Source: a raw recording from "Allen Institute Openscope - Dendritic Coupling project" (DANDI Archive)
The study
The authors image two depths of a visual cortical area at once in awake, head-fixed mice free to run on a wheel, to ask whether coupling between apical dendrites and cell bodies of pyramidal neurons depends on how well visual input matches predictions. Mice are habituated to Gabor-patch sequences and natural movies, whose patterns are violated in later sessions.

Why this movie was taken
It is one of many recordings, not chosen for what it shows; this session has forward movies only. Female mouse 641331 (Rbp4-Cre;Camk2a-tTA;Ai93, 162 days), anteromedial visual area, GCaMP6f in layer 5 pyramidal neurons (brighter when calcium rises). Left: nominal depth 15 µm, aimed at apical dendrites. Right: 365 µm, aimed at cell bodies. Contrast is fixed but set separately per panel; bright cells can ghost in the other panel. 135 frames, 0 to 39.56 s, about 0.3 s apart; two raw frames averaged, smoothed, 3-frame running mean, so fast events are blurred. Motion-corrected by the authors. Scale not recorded. 'Flower' 0.8–9.8 and 20.8–29.8 s; 'worms' 10.8–19.8 and 30.8–39.6 s; blank screen between. Running: mostly 2–30 s, fastest about 18–26 s, still from 30 s.

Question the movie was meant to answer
Does calcium signal in either plane change with the movies, blanks or running, and do the two planes change together?

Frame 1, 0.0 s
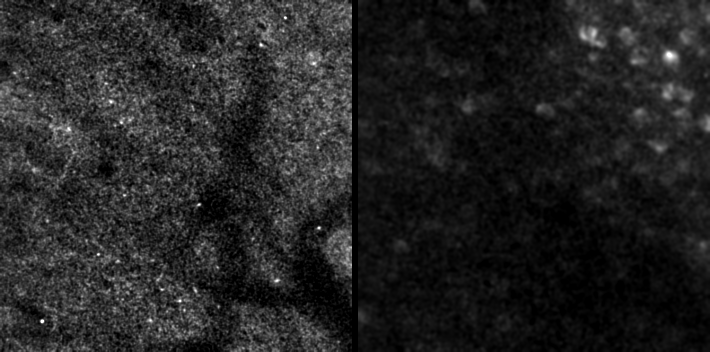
Layer 5 pyramidal neurons integrate two input streams. Their cell bodies and basal dendrites receive mostly local and feedforward drive, while their apical tufts in layer 1 receive feedback from other cortical areas and higher-order thalamus. In other work, spikes propagating back up the trunk and calcium spikes in the apical dendrite link these compartments, and locomotion and arousal alter cortical activity. Here GCaMP6f reports calcium entry at both levels while familiar movies play and the mouse starts and stops running. Without traced trunks, a given dendrite cannot be assigned to a given soma.

At this moment the screen is blank and the main running period has not begun, so this is a brief baseline. The superficial plane shows diffuse, grainy neuropil with scattered puncta, probably small dendritic or axonal profiles, though some may be noise. Dark branching bands are probably surface vessels, which lack indicator. In the deep plane, somata stand out mainly in one cluster, several as rings because GCaMP6f is largely kept out of the nucleus. One soma is far brighter than its neighbours, but a single frame cannot separate recent firing from high indicator expression. The dim remainder could reflect sparse expression, quiet cells or shading by overlying vessels.

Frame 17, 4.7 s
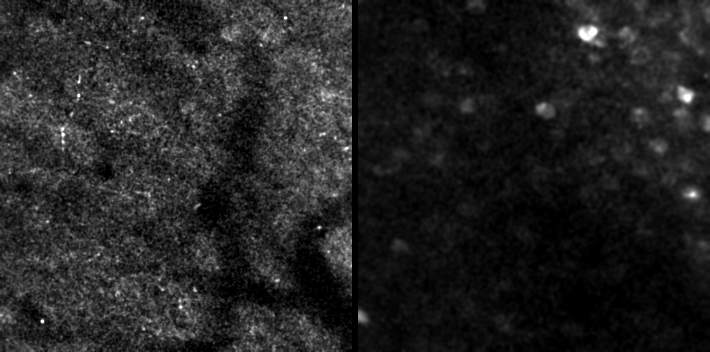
Layer 5 neurons are firing sparsely and in turn, not as one population, now that the flower movie has begun and running starts at about 2 s. The soma that stood out at baseline fades within 0.9 s, so much of its brightness was a decaying calcium transient rather than high expression. A soma beside the cluster peaks at about 0.9–1.5 s, fades, then rises again by 4.7 s, while an adjacent profile lights briefly in between. Far from the cluster, a soma at the field's opposite edge fires strongly, climbing from 3.5 s, peaking near 4.1 s and fading by 4.7 s. By then two cluster somata are bright, probably after bursts of spikes, yet many neighbours barely change. Movie and running overlap, so neither can be credited.

In layer 1, a beaded row of puncta appears by 3.2 s and persists, probably one active tuft branch, while the diffuse neuropil shows no clear rise. No bright soma lies at the matching deep position, which argues against ghosting. The soft patches mirroring the edge soma and the brightest soma at 4.7 s probably are ghosts, not coupling.

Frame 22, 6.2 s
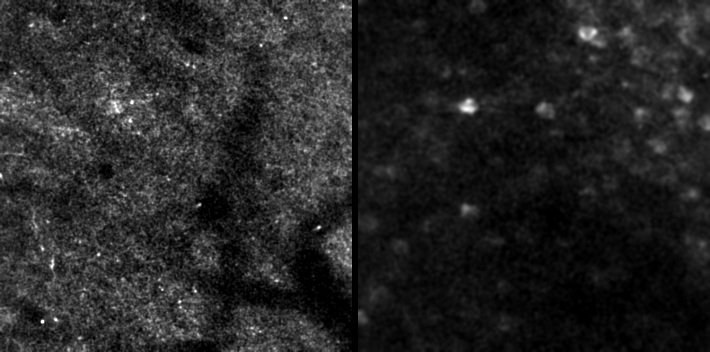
Layer 5 output passes from one small set of neurons to another, although the flower movie and running both continue. Calcium clears from the two cluster somata and a smaller profile below them, all strongly dimmed by 6.2 s, as expected when firing slows and GCaMP6f releases calcium. The soma in the first cluster pair with a clear ring keeps its dark nucleus as it fades. Outside the cluster, a previously dim soma brightens sharply between 5.9 and 6.2 s, probably from a burst, while a second soma below it begins a smaller rise by 5.9 s. Their near coincidence could reflect shared input or chance.

In layer 1, the earlier beaded branch goes quiet by about 5.3 s, and another thin, beaded segment lights from 5.6 s. No bright soma lies at its matching deep position, so it is probably a separate tuft branch. The fuzzy patch at 6.2 s matches the newly bright soma in place and time, so it is probably a ghost; some puncta beside it appeared by 5.3 s and are probably real dendritic signal.

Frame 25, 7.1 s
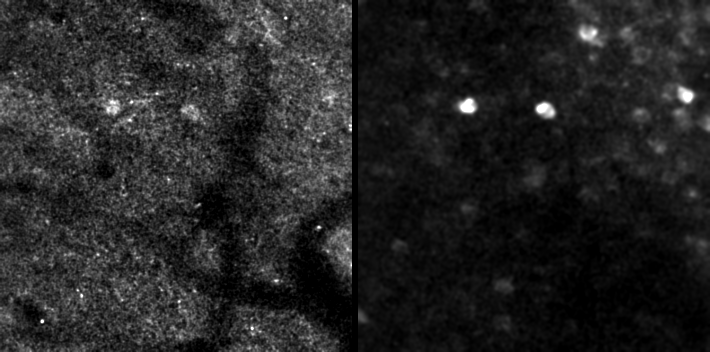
Layer 5 recruitment widens by individual cells while the flower movie and running continue. The soma that fired at 6.2 s gets brighter and holds through 7.1 s, so it probably kept spiking. A neighbour toward the cluster climbs steadily from 6.2 to 6.8 s and then levels off, consistent with a burst or run of spikes. A third soma, at the far edge of the cluster, stays dim through 6.8 s and jumps at 7.1 s. The soma below the first returns toward baseline, and most others barely change. The staggered onsets argue against one synchronous volley, though a shared slow drive remains possible.

In layer 1, soft patches match the first two bright somata and are probably ghosts. The beaded branch beside one peaks at about 6.5–6.8 s and then dims while its deep counterpart stays bright, supporting real dendritic calcium. A forked, fine process elsewhere lights from 6.8 s without a matching deep rise, probably another tuft branch; its parent soma is unknown.

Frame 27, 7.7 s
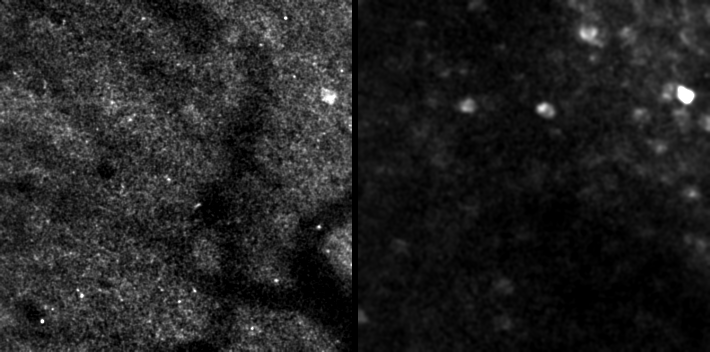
Layer 5 activity shifts again from one set of neurons to another, with the flower movie and running both ongoing. The two somata that led the last interval are losing calcium, the first quickly and the second more slowly. Probably the first stopped spiking sooner, though differences in calcium clearance or a few late spikes in the second would look similar. A dimmer nucleus-like zone emerges in the second as its cytoplasmic signal falls. Meanwhile the soma at the cluster's far edge keeps rising through 7.7 s, consistent with continued spiking, and a small neighbour brightens slightly, from weak firing or light spilling over from it. Most other cluster somata hold steady, so neither a population-wide rise nor a fall accompanies this exchange.

In layer 1, the soft patches fade with the first two somata while a new one grows at the third's matching position, strengthening the ghost interpretation. The forked process persists to 7.4 s and dims by 7.7 s without a matching deep change, consistent with a brief calcium event in a tuft branch.

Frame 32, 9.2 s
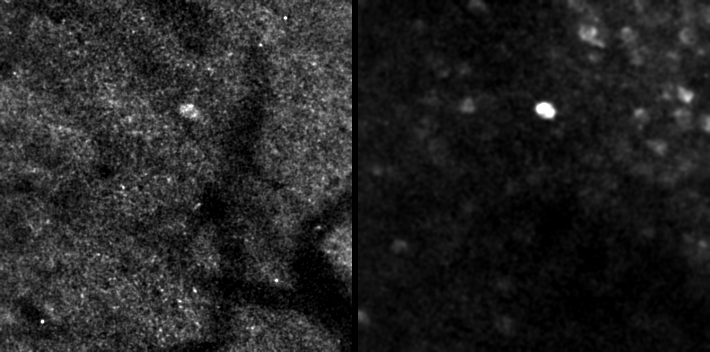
One layer 5 neuron fires again while its recent partners stay quiet. The soma that climbed at 6.2–6.8 s loses calcium until about 8.0–8.3 s, then brightens through 9.2 s beyond its earlier peak. This probably marks a new, stronger burst or run of spikes; the temporal averaging could stretch a single burst into this ramp. The first soma, which rose just before it earlier, keeps fading. The two are therefore not obliged to fire together, though one unpaired burst does not rule out a shared input at the earlier moment. The soma at the cluster's far edge stays very bright to 8.0 s and then declines, as expected once spiking slows and calcium is cleared. A small soma below it also fades, while a few other cluster cells brighten only faintly.

In layer 1, the patch matching the far-edge soma disappears and another grows with the refiring soma, again probably ghosts. A short process beside a vessel dims by 8.9 s with no matching deep change, consistent with a separate local dendritic signal. The diffuse neuropil shows no clear shift under the ongoing movie and running.

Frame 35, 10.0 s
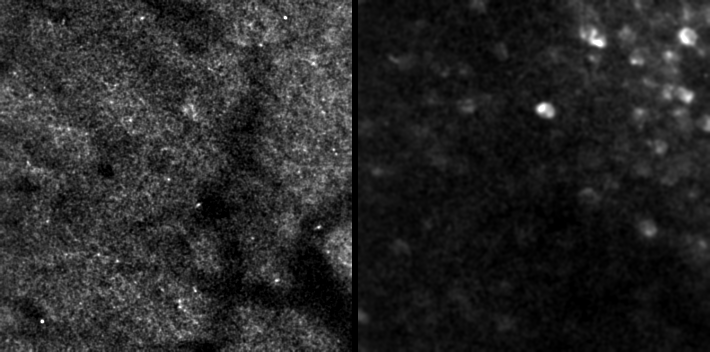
Layer 5 now recruits several neurons nearly together, the closest thing to a shared event so far, around the end of the flower movie at 9.8 s. Between 9.4 and 9.7 s, two somata at the cluster's upper edge and some smaller neighbours brighten, as does a previously dim soma below the cluster, and most rise further by 10.0 s. Shared input probably drove spiking across this subset, perhaps from the movie's last scene or its disappearance. Because the running mean smears onsets across 9.8 s, the frames cannot separate these, and running continues throughout. Other cluster somata hold steady, so the response remains selective. The refiring soma instead loses calcium from about 9.7 s, its dimmer nucleus reappearing.

In layer 1, the refiring soma's probable ghost fades too, and faint patches matching some newly active somata are equally suspect. A short process beside a vessel brightens by 9.7 s with no matching soma, consistent with real dendritic calcium. The diffuse background rises modestly in both planes over the same second. Many weakly active neurites could do this, but so could out-of-focus or shared light reaching both planes.

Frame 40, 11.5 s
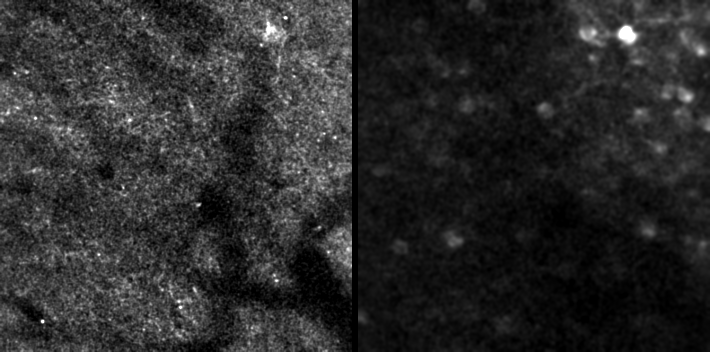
The shared event ends, and layer 5 output passes to a new set of neurons while the background brightens across both planes. The refiring soma loses most of its calcium by 10.6 s. The outer upper-edge soma stays bright to 10.3 s and then falls away, while the soma below the cluster dims and partly recovers by 11.5 s. A soma between the two upper-edge cells starts brightening by 10.9 s and becomes the brightest cell by 11.2–11.5 s, probably after a strong burst. A distant, isolated soma rises with it to a smaller peak. Worms begins at 10.8 s, so its onset may have driven them, but one pass cannot show this and running continues. Fine deep processes also emerge, probably basal or oblique dendrites carrying calcium.

In layer 1, the diffuse signal climbs nearly everywhere from 10.6 s. This could be shared neuropil activity, but the deep background rises with it by a similar amount, so common stray or out-of-focus light may contribute. Above the brightest soma, part of the signal is probably ghost, while a sharp streak and descending thread lack an obvious deep counterpart. This is a candidate for soma–tuft coupling, but a forked process at the same site lit at 6.8–7.4 s with that soma quiet.

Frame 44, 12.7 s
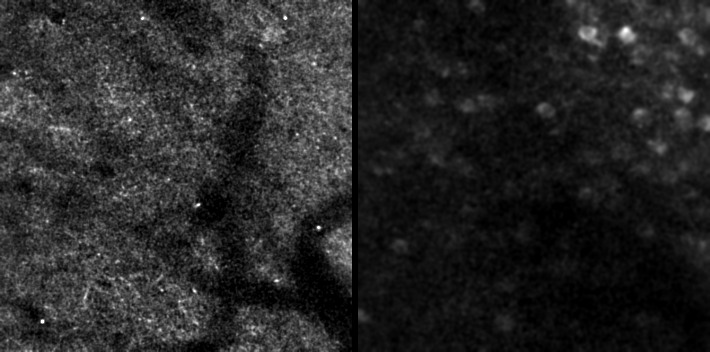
The layer 5 response near the start of worms now winds down, with no comparably strong burst replacing it. The brightest soma holds to about 12.1 s and then loses calcium through 12.7 s, probably because its spiking slowed. The isolated soma that rose with it fades faster, nearly reaching background by 12.1 s, as fits its smaller peak. The soma below the cluster and the fine deep processes also dim. Most cluster somata hold steady, and the outer upper-edge soma brightens only briefly before fading. The movie continues while running slows, so the decline cannot be assigned to adaptation to the movie or to the change in behaviour.

In layer 1, the sharp streak and thread above the brightest soma fade by about 12.1 s, leaving a soft patch that dims with the soma. This separation supports real dendritic calcium superimposed on a probable ghost, though not that the two belong to one neuron. The diffuse signal eases from its peak in both planes but stays above its level during flower. Elsewhere, a short process lights from 11.8 s, peaks around 12.1–12.4 s and fades by 12.7 s without a matching deep soma, probably a brief tuft event, although slight depth movement during running could contribute.

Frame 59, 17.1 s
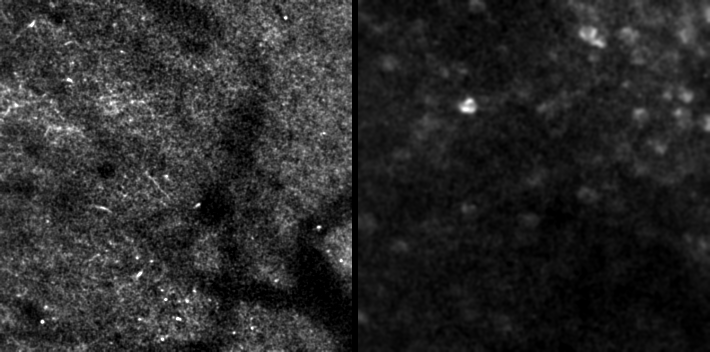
Two layer 5 neurons fire together strongly, then activity spreads to other cells and, late on, to many layer 1 processes. An upper-edge soma and the isolated soma that refired at 9.2 s both rise from about 13.3 s and are very bright by 13.6 s, while the mouse is running slowly. The isolated soma dims first, by 14.8 s, and reaches its starting level by about 15.6 s. The upper-edge soma stays bright to 14.8 s and fades over the next second, so its spiking probably lasted longer. Shared input is possible, but one coincidence cannot establish it. A far-side cluster soma brightens and fades around 16 s. By 17.1 s the outer soma that led at 6.2 s rises sharply again, with the soma below it, though worms is now playing.

In layer 1, patches matching the first pair are probably ghosts. A diagonal thread lights at 13.3–13.6 s where the streak appeared at 11.2 s, although the deep soma beneath is now fading, so dendrites there can light without it. Puncta gather at 16.5 s, and by 17.1 s scattered fine branches light without matching somata, the broadest tuft signal so far. Several faint deep profiles brighten too, so slight depth movement could contribute, although several fixed puncta barely change.

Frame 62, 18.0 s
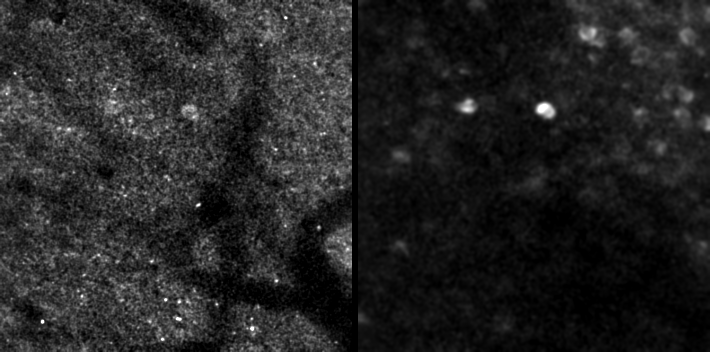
Layer 5 firing passes from the outer isolated neuron to the one nearer the cluster as the widespread layer 1 signal collapses. The outer soma stays bright to 17.7 s and dims by 18.0 s, probably as its spiking slows. The nearer soma emerges from near background at 17.4 s with a dimmer nuclear zone and keeps brightening through 18.0 s, probably after a burst. These are the two cells that fired in the same order at 5.9–7.1 s during flower, and the soma below the outer one again rises weakly first. The order therefore does not require the flower movie. Shared input or a connection could set it. A small outlying soma brightens only modestly.

In layer 1, the fine branches persist at 17.4 s, weaken by 17.7 s and are mostly gone by 18.0 s, while many puncta remain. Several faint deep profiles rise and fall over the same interval. Running is quickening, so a brief jolt in depth could show structures at both levels for a moment. However, several fixed puncta keep nearly the same brightness, so a short, shared tuft event is at least as likely. The soft round patches matching the two bright somata follow their timing and are probably ghosts.

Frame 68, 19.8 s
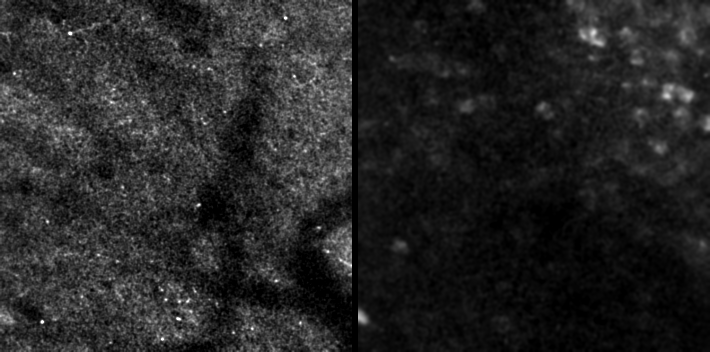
Layer 5 activity is quiet outside the cluster, then shifts to a few other cells as worms nears its end and running is at its fastest. The soma between the isolated cell and the cluster stays bright to 18.3 s, then loses calcium smoothly to a faint residue by about 19.5 s, as expected after a burst ends. The isolated soma fades sooner. In the cluster's far-side pair, one cell brightens gradually, while its partner rises mainly from 19.5 to 19.8 s. A soma at the field's opposite edge emerges by 19.2 s and keeps rising, so the new firing is spatially scattered. Faster running clearly does not raise the whole population.

In layer 1, the patch matching the decaying soma disappears with it, again probably a ghost, as is a late patch matching the edge soma. A beaded process lights from 19.2 s, and a streak appears in the tissue beside the large vessel, neither with a matching bright soma. These are probably tuft branches, but faint deep processes also emerge, so running-related depth movement could contribute.

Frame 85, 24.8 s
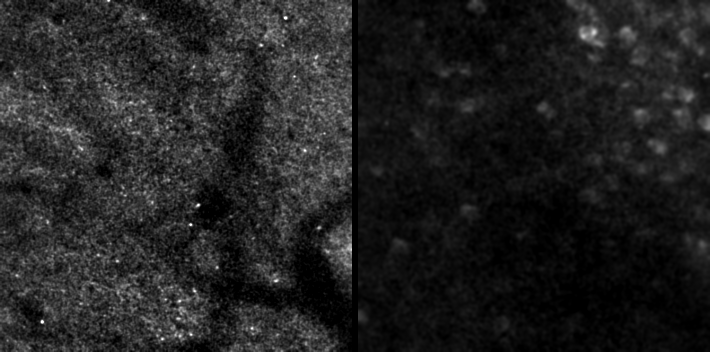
Layer 5 settles into weak firing as worms gives way to the blank and then to flower's second showing, with running still near its fastest. The edge soma loses most of its calcium by 20.7 s, while the far-side pair stays bright until about then and dims by 21.6 s, consistent with bursts that ended around the movie change. A small, compact profile in the cluster lights from 21.0 s, peaks near 21.8 s and is gone by 23.0 s. A mid-field soma is clearest at about 21.8–23.0 s, then weakens. Around 23.6–23.9 s the edge soma brightens again slightly, about 20 s after its strong burst at 3.5–4.4 s. The cluster pair that was bright at 4.7 s stays near baseline at the matching point. Early flower therefore evokes at most a weak, partial repeat.

In layer 1, the earlier beaded process disappears by 20.7 s. Fine branches light around 22.4 s, including some beside the large vessel, and mostly fade by 23.0 s without matching bright somata, suggesting brief tuft calcium. However, several faint deep somata also become more distinct from 21.6 s, so running-related depth movement probably contributes in both planes. The diffuse neuropil shows no sustained rise.

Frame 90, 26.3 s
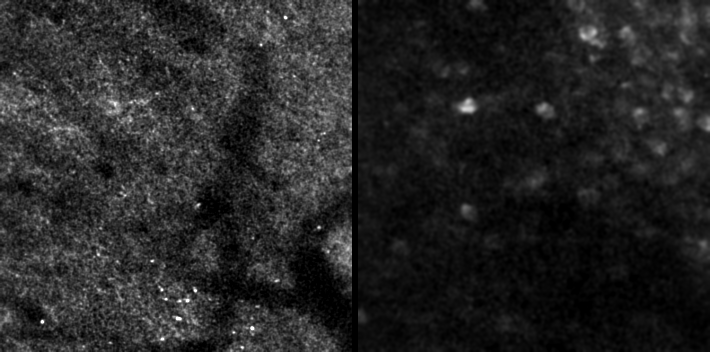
Layer 5 firing picks up again in the two isolated neurons outside the cluster as flower continues and the fastest running ends. The nearer soma brightens by 25.4 s and holds a plateau through 26.3 s, while the outer one begins rising at 26.0 s and jumps by 26.3 s, probably from a stronger burst. The soma below the outer one brightens modestly, and the cluster shows no collective rise. These are the same cells, in the same positions, that fired 20 s earlier: the nearer soma held a similar plateau at 5.0–6.2 s, and the outer one jumped at 5.9–6.2 s, at nearly the same point in flower. Movie content may therefore drive them, although the outer soma also fired in worms at 17.1 s.

In layer 1, a thin process beyond the large vessel lights at 25.1–25.7 s and fades by 26.0 s without a matching soma transient, probably brief tuft calcium. Clustered puncta brighten separately and have been clearer since running quickened, which suits a small depth shift. The patch matching the latest soma is probably mostly ghost.

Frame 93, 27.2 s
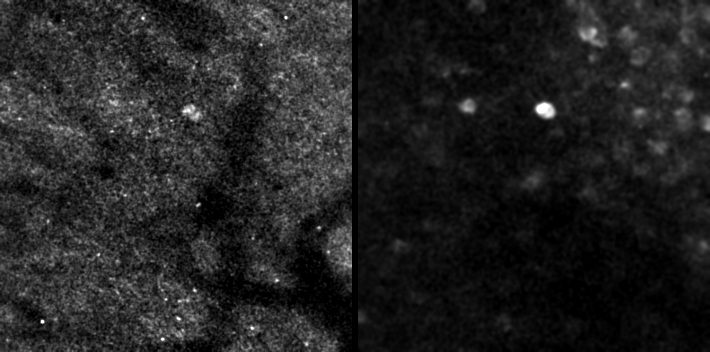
Layer 5 firing passes from the outer isolated neuron to the one nearer the cluster, as flower and running continue. The outer soma peaks around 26.6 s and loses much of its calcium by 27.2 s, probably because its burst has ended. The nearer soma leaves its plateau by 26.6 s and surges by 26.9 s, consistent with a new, stronger burst. The soma below is nearly back to background by 26.9 s, while the cluster shows no collective rise.

This repeats the sequence at 5.9–7.1 s: an outer soma, a weaker one below, then a neighbour toward the cluster, at nearly the same point in flower. That strengthens the case for a movie-locked response, although two showings cannot prove it. The same cells also fired in this order in worms at 17.1–18.0 s, so flower's content cannot be the only trigger. A connection between the two neurons or input common to both movies would also fit.

In layer 1, a patch matching the nearer soma appears with its surge and is probably a ghost. Clustered puncta without matching somata weaken by 27.2 s, consistent with fading dendritic calcium or slight depth movement.

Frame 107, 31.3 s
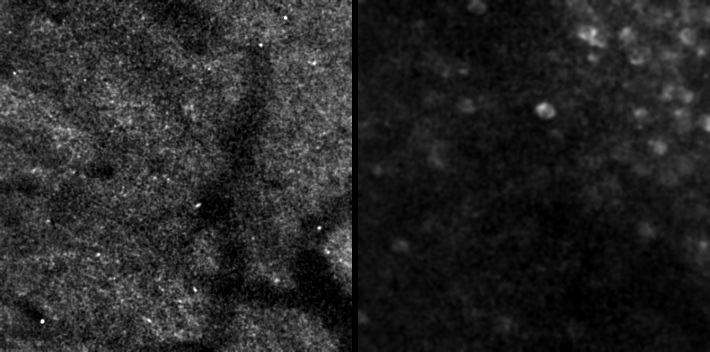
One layer 5 neuron keeps firing through the rest of flower, then winds down as the screen blanks and the mouse stops running. The nearer soma dims to a minimum near 28.0 s, brightens again to 29.8 s, then loses calcium through 31.3 s until its darker nucleus shows. The dip, rebound and decline fall about 20 s after those at 8.0–10.6 s, strengthening the movie-locked reading. The earlier decline occurred during running, so stopping is not needed to explain this one.

At 29.8–30.4 s a compact cluster soma lights and a few neighbours brighten modestly, repeating the end-of-flower recruitment at 9.7–10.3 s. The compact soma responds at least as strongly as before, but the outer upper-edge soma is much weaker, so the same event recruits its members unequally. The compact soma is nearly back to baseline by 31.3 s. No strong burst has yet followed worms onset, weakening the 11.5 s suggestion of an onset response.

In layer 1, the matching patch fades with the nearer soma, supporting a ghost. A short streak lights only around 29.2 s without a matching soma, probably dendritic calcium. Clustered puncta largely disappear by 30.7 s, so calcium decline or a depth shift as running stops could explain them.

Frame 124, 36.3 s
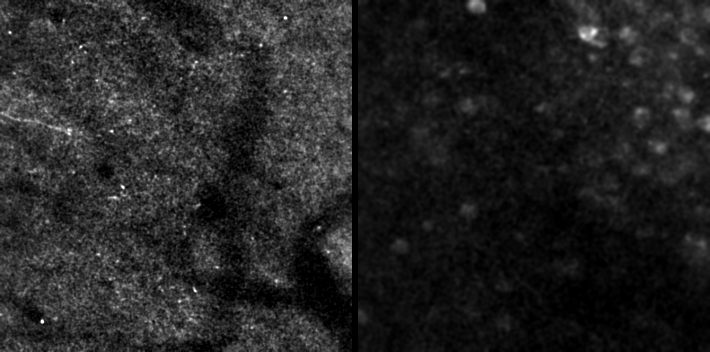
Layer 5 output stays sparse now that the mouse is still and worms is playing again, while layer 1 shows clear dendritic signal. The neuron that dominated the end of flower holds a weak level to 31.9 s and is only a faint profile by 33.1 s. The soma below the cluster peaks at 31.9 s, about 20 s after its smaller rise near worms onset, and a far-edge cluster soma follows at 32.2–32.5 s. The soma that was brightest at 11.5 s stays quiet, so any onset response is partial. An upper-edge cluster soma brightens by 33.7 s and remains bright, with some fluctuation, to 36.3 s. Its timing recalls the firing near 13.6 s, but its strong isolated partner does not fire. Late on, an isolated soma at the field's edge rises too.

In layer 1, the diffuse signal peaks again around 31.6–31.9 s in both planes, more weakly than at 11.5 s. A process beside the large vessel lights at 32.2 s and is gone by 33.1 s. A long, beaded branch lights by 33.1 s, peaks around 33.7 s, weakens and returns at 36.3 s without a matching bright soma. A separate short process is also clearest at 33.7 and 36.3 s. The two could share a parent tuft or input, or enter focus together, though running cannot be shifting them now.

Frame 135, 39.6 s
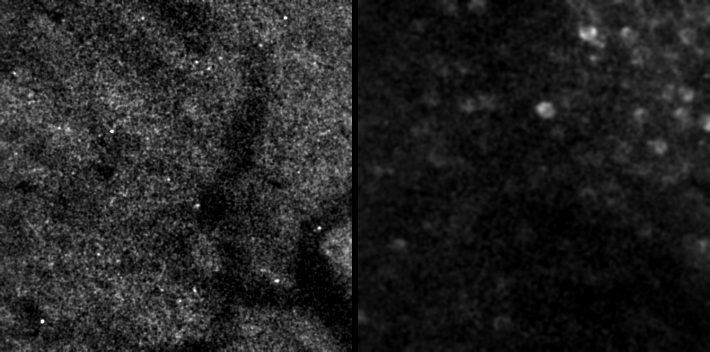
Layer 5 keeps passing brief activity between scattered neurons to the end of worms, although the mouse is still. The upper-edge cluster soma peaks around 36.9 s and slowly loses calcium, while the soma at the field's edge fades sooner. An isolated soma lights at 37.5–37.8 s and is largely gone by 38.4 s, when the soma beside the outer neuron peaks. The nearer soma, the one that dominated the end of flower, stays near baseline until about 38.7 s and then climbs to a bright level by 39.6 s, probably after a burst. The outer neuron remains silent throughout. At the matching point of the first worms showing it fired at 17.1–17.7 s, with the nearer soma following at once, so that sequence does not repeat. Worms content and time since onset are the same now, but running differs, so behavioural state, adaptation or chance could explain the failure.

In layer 1, the long branch and short process fade by about 37.5 s. A different beaded process lights at 36.9 s, then a forked one at 37.8–38.4 s, without matching bright somata. Their separate timing, with some fixed puncta persisting, favours local tuft calcium over a field-wide depth shift. Neither plane shows sustained dependence on movie, blank or running, and soma–tuft coupling remains unproven.

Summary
Layer 5 pyramidal neurons combine local and feedforward drive near the soma with feedback reaching the apical tuft in layer 1. GCaMP6f shows sparse firing passed between a few cells, never a rise in all somata. In the first flower movie, an edge soma fired (3.5–4.4 s), then an isolated outer soma and a neighbour nearer the cluster (5.9–7.1 s), a far-edge cluster soma (7.1–8.0 s) and a small group around the movie's end (9.4–10.3 s). In worms, one upper-edge soma fired at 11.2–12.4 s, and another fired with the nearer soma at about 13.6 s. The outer-then-nearer order returned at 17.1–18.0 s and in the second flower (26.3–26.9 s). It was absent from the second worms, where the nearer soma fired alone at 39.6 s.

In layer 1, thin branches lit briefly, most broadly at 17.1 s. Round patches that copied bright somata, as at 7.7 s, were probably ghosts. The diffuse signal rose in both planes at about 11.5 s and stayed raised until about 17.7 s.

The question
The movie answers this partly. Some deep cells probably follow flower: the outer and nearer somata repeated their time courses 20 s apart. In a recording of this field four days later, a soma at the outer cell's matching position fired about 5.5 s into both flower showings. Flower is not required, however, since the pair also fired in one worms showing. The end-of-flower group repeated at 29.8–30.4 s, but blanks are too short to separate from movie endings. Running does not drive a rise in all somata, since strong transients occur while it is slow (13.6 s) and the mouse still (36.9 s). The diffuse signals of the two planes do change together throughout. They do so by similar amounts, so shared or out-of-focus light could produce this without soma–tuft coupling. Most matching local signals are probably ghosts. The streak at 11.2–11.5 s is the best coupling candidate, but processes at that site also lit at 6.8–7.4 and 13.6 s without a rise in the soma below.

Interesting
First, the outer soma preceded the nearer one in three of four showings, 5–7 s after onset. Elapsed time alone does not explain this, because the second worms failed. Shared scene tuning, a connection, or gating by running remain possible. I am confident of the repeat and unsure of its cause. Shuffled scenes at matched running speeds, plus paired recordings, would separate these.

Second, layer 1 branches often lit without a matching bright soma (33.7, 37.8–38.4 s, mouse still). In primary visual cortex, almost all tuft events in layer 5 neurons also appear at the soma [PMC6974354]. Parent somata outside the imaged plane are therefore more likely than isolated dendritic spikes. Confidence is moderate. Sparse labelling with traced trunks and faster volumetric imaging would test it.

Third, grouped layer 1 puncta are clearer during faster running (16.5–28 s) and go when it stops. A small depth shift is likely. The fine branches at 17.1 s came and went within about 1.5 s as running quickened, so they may instead be a shared tuft event. Confidence is low to moderate. A calcium-independent red marker with z-tracking would distinguish them.

